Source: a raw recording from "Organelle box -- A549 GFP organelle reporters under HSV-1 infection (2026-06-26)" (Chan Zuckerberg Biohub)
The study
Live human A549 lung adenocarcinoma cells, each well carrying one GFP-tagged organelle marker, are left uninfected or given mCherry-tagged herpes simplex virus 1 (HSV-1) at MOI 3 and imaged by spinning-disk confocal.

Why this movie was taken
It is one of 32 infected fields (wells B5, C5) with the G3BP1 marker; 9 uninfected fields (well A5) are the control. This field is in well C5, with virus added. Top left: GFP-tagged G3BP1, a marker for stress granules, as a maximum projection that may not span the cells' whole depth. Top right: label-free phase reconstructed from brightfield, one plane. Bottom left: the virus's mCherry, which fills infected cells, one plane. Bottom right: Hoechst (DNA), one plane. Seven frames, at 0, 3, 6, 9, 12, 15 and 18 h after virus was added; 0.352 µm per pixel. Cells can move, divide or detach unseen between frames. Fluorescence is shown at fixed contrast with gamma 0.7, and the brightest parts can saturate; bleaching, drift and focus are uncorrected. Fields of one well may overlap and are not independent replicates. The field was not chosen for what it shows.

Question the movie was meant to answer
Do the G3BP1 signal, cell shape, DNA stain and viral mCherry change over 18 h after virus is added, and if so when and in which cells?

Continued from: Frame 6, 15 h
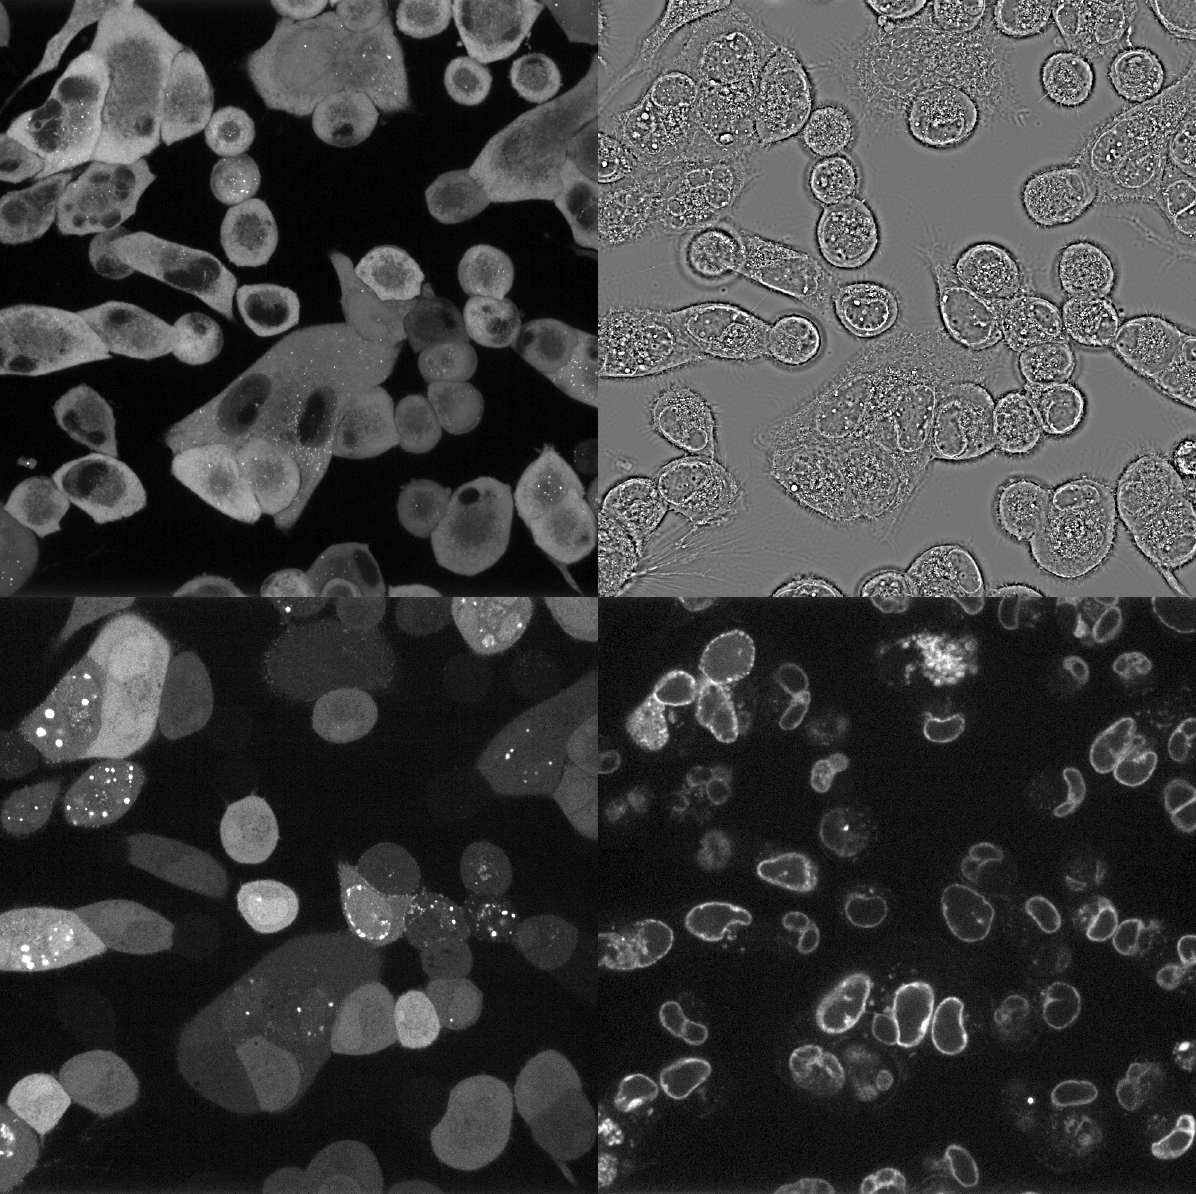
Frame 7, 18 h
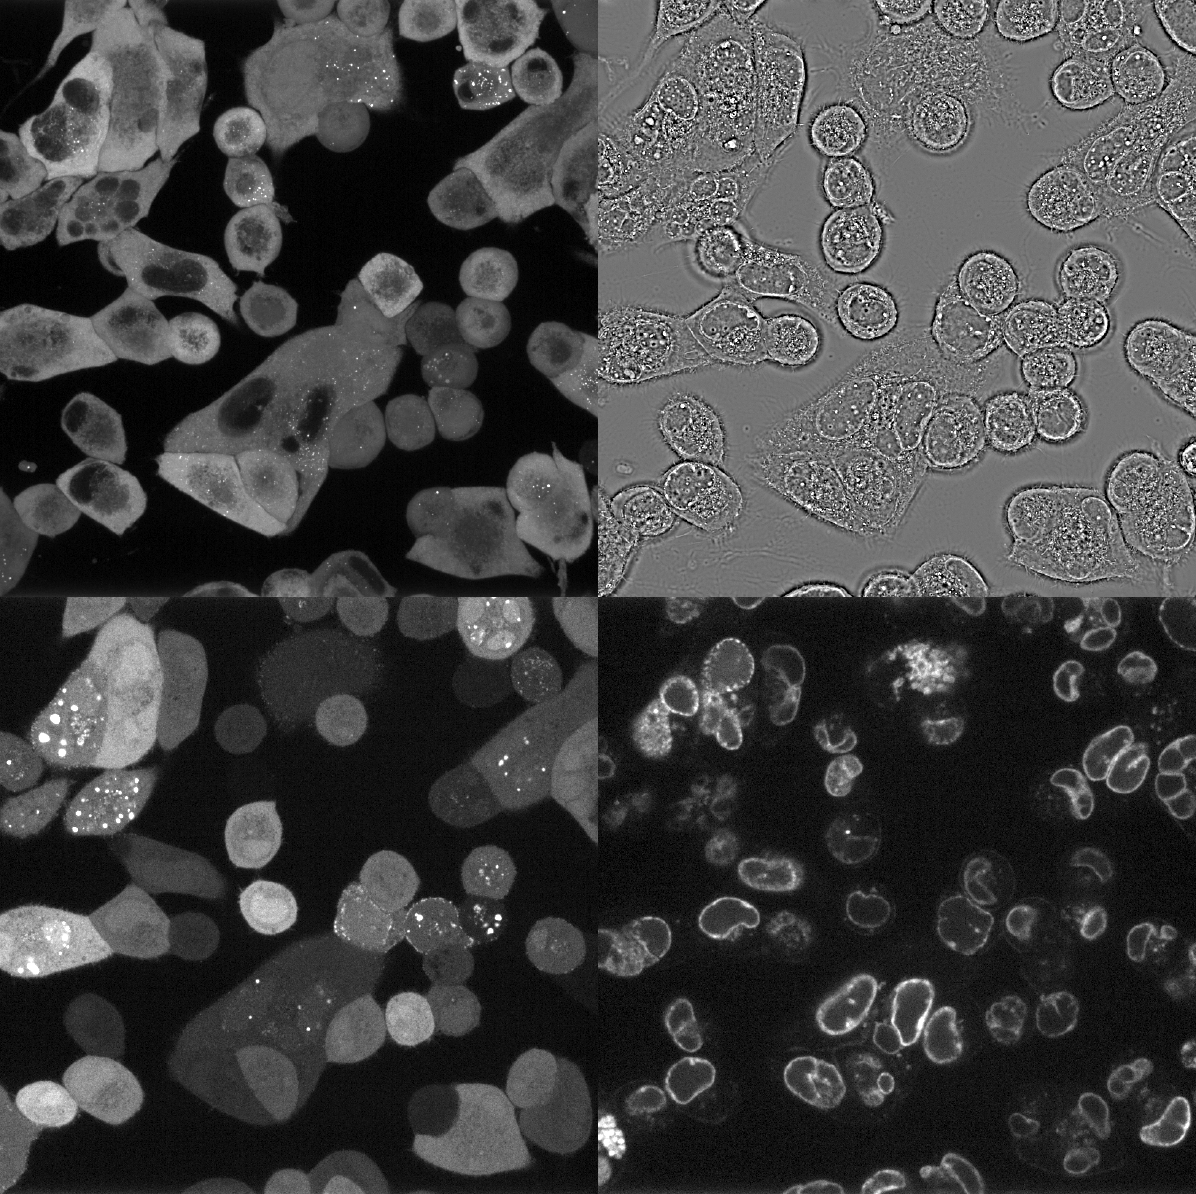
Infection has reached nearly every cell: 48 of 49 measured nuclei now carry mCherry above background, and late responders are clearer than at 15 h. Established foci persist, with little overall gain in the giant cell.

G3BP1 continues a slow, field-wide fall: its mean level over cells is about 40% below that at 0 h. Three uninfected fields lost only 7–10%, so bleaching explains little. In a compact, strongly mCherry-positive cell, G3BP1 has dimmed and its sharp nuclear shadow has nearly gone, although its outline changed little and its Hoechst rim remains. A round cell beside the top multi-clumped cell and one against the giant cell also dim. Protein loss, perhaps through virus-induced shutoff of host synthesis, with some leakage into the nucleus, would fit; axial movement could contribute.

Granules remain a minority response that can return: one of the upper-right pair, still mCherry-dim, regains bright puncta, while its brighter partner, which now has mCherry foci, stays diffuse. A sphere barely above background keeps its own, the giant cell retains specks, and puncta roughly double in the multi-clumped cell. Strongly infected cells mostly lack them, consistent with viral suppression, but the focus-bearing upper-left cell is an exception. Several infected cells have respread into angular shapes, so many remain attached and mechanically active at 18 h.

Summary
HSV-1 takes over these A549 cells unevenly. It expresses its genes and remodels nuclei while most cells make no stress granules. At 0 h the cells formed a spread layer with cytoplasmic G3BP1 and no mCherry. Contraction began by 3 h and left many cells round by 6 h, when the reporter was just detectable in a few; cell cover fell from 93% to 58% of the field by 9 h without loss of nuclei. About a third of nuclei were positive at 9 h, three quarters by 12 h and nearly all by 18 h. Nuclei with Hoechst-poor interiors and bright rims appeared at 6 h, marked 13 of 16 mCherry-positive nuclei at 9 h, and were the majority by 12 h, probably because replication compartments push host chromatin outward (as in PMC6832731). mCherry foci, hinted at in one cell at 6 h, were clear by 9 h and grew, perhaps where viral proteins collect. G3BP1 stayed mostly diffuse in strongly infected cells, as viral suppression of PKR signalling would predict, and its level fell steadily, by about 40% over 18 h. Granules came, went and once returned in a minority. Several cells respread from 12 h, so rounding was partly reversible and did not mean death.

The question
Yes, all four readouts changed: shape from 3 h in most cells, mCherry and rimmed DNA from 6 h, and G3BP1 in two ways. Puncta appeared in a few cells from 3 h, mostly in cells dark or dim in mCherry, with exceptions in the giant cell and one strongly infected cell. The overall G3BP1 level fell across the field. Three uninfected fields checked showed no mCherry, almost no rimmed nuclei, no general rounding, increasing cell cover and only a 7–10% G3BP1 fall, so these changes go with added virus rather than bleaching. Two other infected fields also rounded and dimmed (34% and 40%). Limits remain: uninfected fields began sparser, rounding preceded the reporter, dark cells may be infected, thickness alters the projection, and three-hour gaps can hide brief granules.

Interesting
1. Some infected cells stay diffuse while others build foci. Of two upper-left neighbours, one kept and enlarged its foci from 9 to 18 h while the other was bright without them. This could mean that some infections stall before assembly. The difference is clear in one plane; the meaning is a guess. Test with z-stacks, ICP8 and capsid staining, and a replication inhibitor.

2. A nucleus in the upper-left focus-bearing cell was rimmed at 6 h with no detectable mCherry, and the cell was positive at 9 h; the giant cell's nuclei were rimmed when its mCherry was barely above background. Chromatin displacement may reveal infection earlier than this reporter. Confidence is moderate, because focus and nucleoli matter. Test with ICP4 or ICP8 staining and viral DNA labelling, against uninfected nuclei.

3. Three round cells held granules while mCherry-dark, lost most of them by 15 h as mCherry first rose, and were brighter at 18 h; the dimmer of the upper-right pair regained granules. A stress response may delay viral expression, or early viral proteins may clear granules. Confidence is low: three cells and three-hour steps. Test by imaging every few minutes, with G3BP1/2-deficient cells and staining for phosphorylated eIF2α.

